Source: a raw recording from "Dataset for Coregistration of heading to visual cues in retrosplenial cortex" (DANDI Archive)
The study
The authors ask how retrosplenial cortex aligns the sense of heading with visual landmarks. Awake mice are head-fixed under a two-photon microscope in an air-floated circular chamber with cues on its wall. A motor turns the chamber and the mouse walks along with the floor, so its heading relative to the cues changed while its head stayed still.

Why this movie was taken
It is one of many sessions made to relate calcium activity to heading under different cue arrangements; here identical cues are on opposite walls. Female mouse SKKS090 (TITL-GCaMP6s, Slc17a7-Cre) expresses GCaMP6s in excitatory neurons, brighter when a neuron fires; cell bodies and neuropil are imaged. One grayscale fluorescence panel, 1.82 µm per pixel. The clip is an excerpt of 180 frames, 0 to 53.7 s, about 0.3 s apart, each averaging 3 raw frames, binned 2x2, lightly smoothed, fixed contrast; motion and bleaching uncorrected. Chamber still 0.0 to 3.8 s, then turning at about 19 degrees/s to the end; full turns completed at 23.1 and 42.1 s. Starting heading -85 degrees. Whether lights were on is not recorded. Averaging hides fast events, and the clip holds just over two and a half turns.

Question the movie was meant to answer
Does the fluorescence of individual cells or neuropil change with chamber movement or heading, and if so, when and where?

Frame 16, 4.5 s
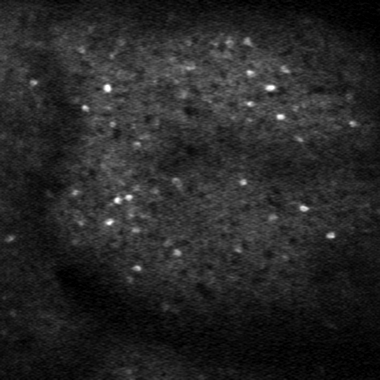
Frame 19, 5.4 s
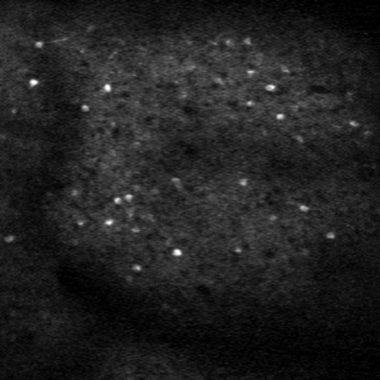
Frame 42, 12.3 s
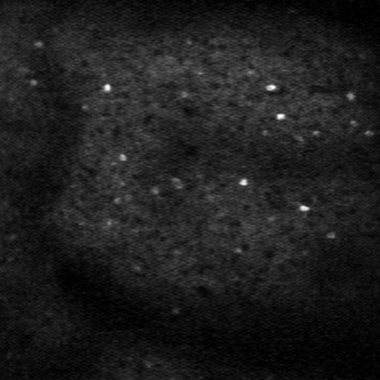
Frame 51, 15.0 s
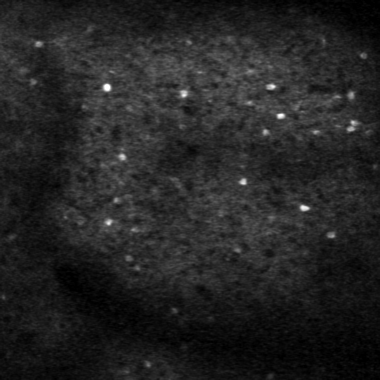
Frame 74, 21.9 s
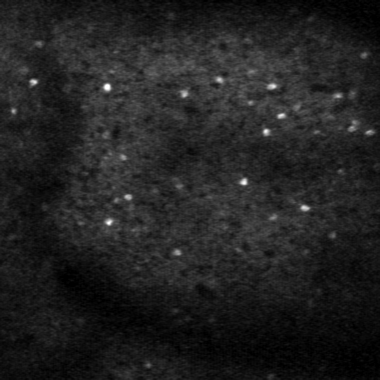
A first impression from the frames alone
Brief field-wide calcium events about every 1.5 to 2 s recruit a repeating subset of dim neurons, with the chamber still or turning. Seen: neuropil brightens across the field for one to three frames near 1.5, 3.0 and 4.5 s, and again near 15.0, 16.5, 18.0, 19.8, 28.5, 37.2, 48.3, 50.1, 51.6 and 53.1 s, by up to about a quarter. Many of the same dim somata rise each time, while some right-hand somata dim and most bright core cells hold. The events occur at many headings and begin before the turn. Known: retrosplenial cortex can show internally generated slow rhythms, arousal and locomotion modulate cortex, and abnormal brief synchronous events have been reported in some transgenic GCaMP6 lines. Inference: this may be a shared input from stepping, arousal or an internal oscillation, or a line-related synchronous event. The background does not mention it, and the notes found it not prominent in four other recordings examined.

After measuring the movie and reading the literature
Brief retrosplenial brightenings accompany small image shifts
In this head-fixed mouse on a turning floor, the imaged patch of retrosplenial cortex brightens briefly, typically every 1.8 seconds, and 20 of 28 such events came with larger than usual small shifts of the brain image, which suggests but does not prove a link to body movement.

What this clip cannot show comes first. There is no limb, whisker, pupil or floor-sensor trace and no static red marker, so the cause of the events is untested. Strict periodicity is only tentative: if any lag from 1.2 to 3.9 s is allowed, the autocorrelation peak has p=0.066, and 0 of 5 other clips share it.

What is seen: the excitatory population in this retrosplenial field flickers as a whole. In 53.7 s there are 29 neuropil peaks, typically 1.8 s apart, averaging a 13% rise and decaying over two or three frames. After neuropil subtraction 43 of 220 candidate somata rise reliably, against 1 expected, and the pattern repeats between independent halves. Membership is loose: a typical ROI joins 3 of 29 events, the most faithful 14. The first reader was right on these points. Other points fail: dimming cells number 1 of 220, as in the null; bright cells rise too, and clipping does not explain the impression; the 4.5 s event belongs to turn onset. With two events before turning, independence from turning is not established.

The added observation is a link to small image shifts. Here 20 of 28 events have above-median displacement (13.9 expected, p=0.006), and displacement and neuropil are coherent near the event rate (0.64, above all 161 circular shifts, a check, and above displacement borrowed from other clips). In the other clips the event count exceeds chance in 3 of 5; 561 is marginal and 527 shows nothing (6 of 12). The link is therefore common but not universal. Events do not repeat by heading.

Image motion could in part produce this. Texture contrast shows no defocus, events with little in-plane deviation remain nearly as large and the autocorrelation survives shift regression. Yet recruited-cell pattern differs with displacement (0.38 against 0.63 for random splits), and event residuals resemble one another slightly more than random ones. Axial motion probably contributes to some soma responses. Vessel occlusion is about ten times too small by GFP controls in V1. Three-frame averaging blurs onsets, so sub-0.3 s order is unresolved, and a short excerpt may have caught a regular stretch.

I infer steps, postural corrections or twitches, or a shared arousal drive, at about 0.62. Interictal-like events remain possible, since their 0.1-0.5 Hz range is near our 0.54 Hz, but size is graded and regularity varies between sessions. The nearest opened paper shows locomotion modulating retrosplenial neurons; only the brief event form is left as new. The source passages read treat neuropil as contamination. This is an ordinary kind of activity, scored low.

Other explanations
1. Axial or focus motion: sole cause 0.13, some contribution about 0.5. For: events coincide with displacement; the ROI pattern differs between low- and high-displacement events (14 v 14 r 0.38, random 0.63); fine-texture residuals are slightly more alike at events than at random frames (0.133 v 0.092). Against: texture contrast relative to neuropil unchanged (0.995 v 1.003; simulated 1 px blur gives 0.88); correlation to reference 0.789 v 0.787; 10 of 29 events with in-plane deviation <0.15 px keep amplitude 0.083 v 0.102; rhythm survives shift regression (residual 0.22). A shift to equally sharp tissue is not excluded.
2. Intrinsic slow rhythm or arousal cycle not requiring movement: 0.11. For: 8 of 28 events without above-median displacement, most variance unexplained by shift. Needs LFP or video.
3. Line-related interictal-like events: 0.08. For: our 0.54 Hz is close to the 0.1-0.5 Hz range with 0.5-1 s refractory period in PMC5604087, and such events show in two-photon field means. Against: graded size, movement coupling, 1.8 s regularity in 0 of 2 other clips of this mouse; Slc17a7 lines there had events in 1 of 5 (with Ai93) and 0 of 7 (Ai95). This exact reporter was not in the passages read.
4. Haemodynamic occlusion: 0.03. About 1% GFP change at locomotion onset in PMC12119086, V1, against 13% here.
5. Laser or detector gain: 0.02. Tile pattern non-uniform and reproducible; most ROIs do not join.
6. Periodic wall pattern: 0.01. No heading-locked repeat.

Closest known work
NEAREST OPENED: PMC7438634 (passages): locomotion modulates single retrosplenial CaMKII neurons, more than V1, in light and dark, with run-speed correlations. Same area, excitatory cells, head-fixed two-photon. Differs: run speed or moving v still state, GCaMP6f, fixed-axis treadmill; brief field-wide events were not in the passages read. What is left as new is only the brief event form and its timing with image shift.
PMC13326863 (opened, passages): brief whisking with whole-body twitches modulates 6.3% of auditory cortex excitatory neurons. Same kind of event; different area, mice not walking, movement filmed.
PMC5604087 (opened): interictal-like events in GCaMP6 lines; brief and periodic, but stereotyped and mainly other genotypes and more anterior cortex.
PMC12119086 (opened, passages): occlusion artefact about 1% in GFP.
Abstract only: PMC11209646 (arousal and global voltage), PMC5519560 (coherent V1 neuropil), PMC10060225 (3 Hz posteromedial rhythm under ketamine, humans).

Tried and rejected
Clipping as the reason bright cells seem to hold: 0 of 220 ROIs clipped, withdrawn. Strict rhythm: lag-free p=0.066, kept as tentative. Heading locking: rejected. Travelling wave: lag spread 0.026 s, vertical r -0.31, which slow-axis scan timing could give; no claim. Defocus: contrast unchanged, but residual similarity 0.133 v 0.092 left open. Uniform gain: the bright-pixel ratio of a check repeated on unsaturated ROIs. Dimming somata: none above chance. Amplitude scaling with displacement: weak. Texture-gain value 0.81 in a check is diluted by noise and not used. One search failed, allowance spent.
DATA HANDLING. Averaging 3 frames at 10 Hz cannot create 13% asymmetric events but smears onsets, so lead or lag under 0.3 s is unresolved. Aliased heartbeat near 10 Hz is not tested on raw frames; sharp rise and slower decay (derivative skew 0.84) and 13% size argue against it. Display gamma was inverted before measuring. Registration was rigid and estimated from the same images that give brightness. A 53.7 s excerpt may by chance catch an unusually regular stretch.

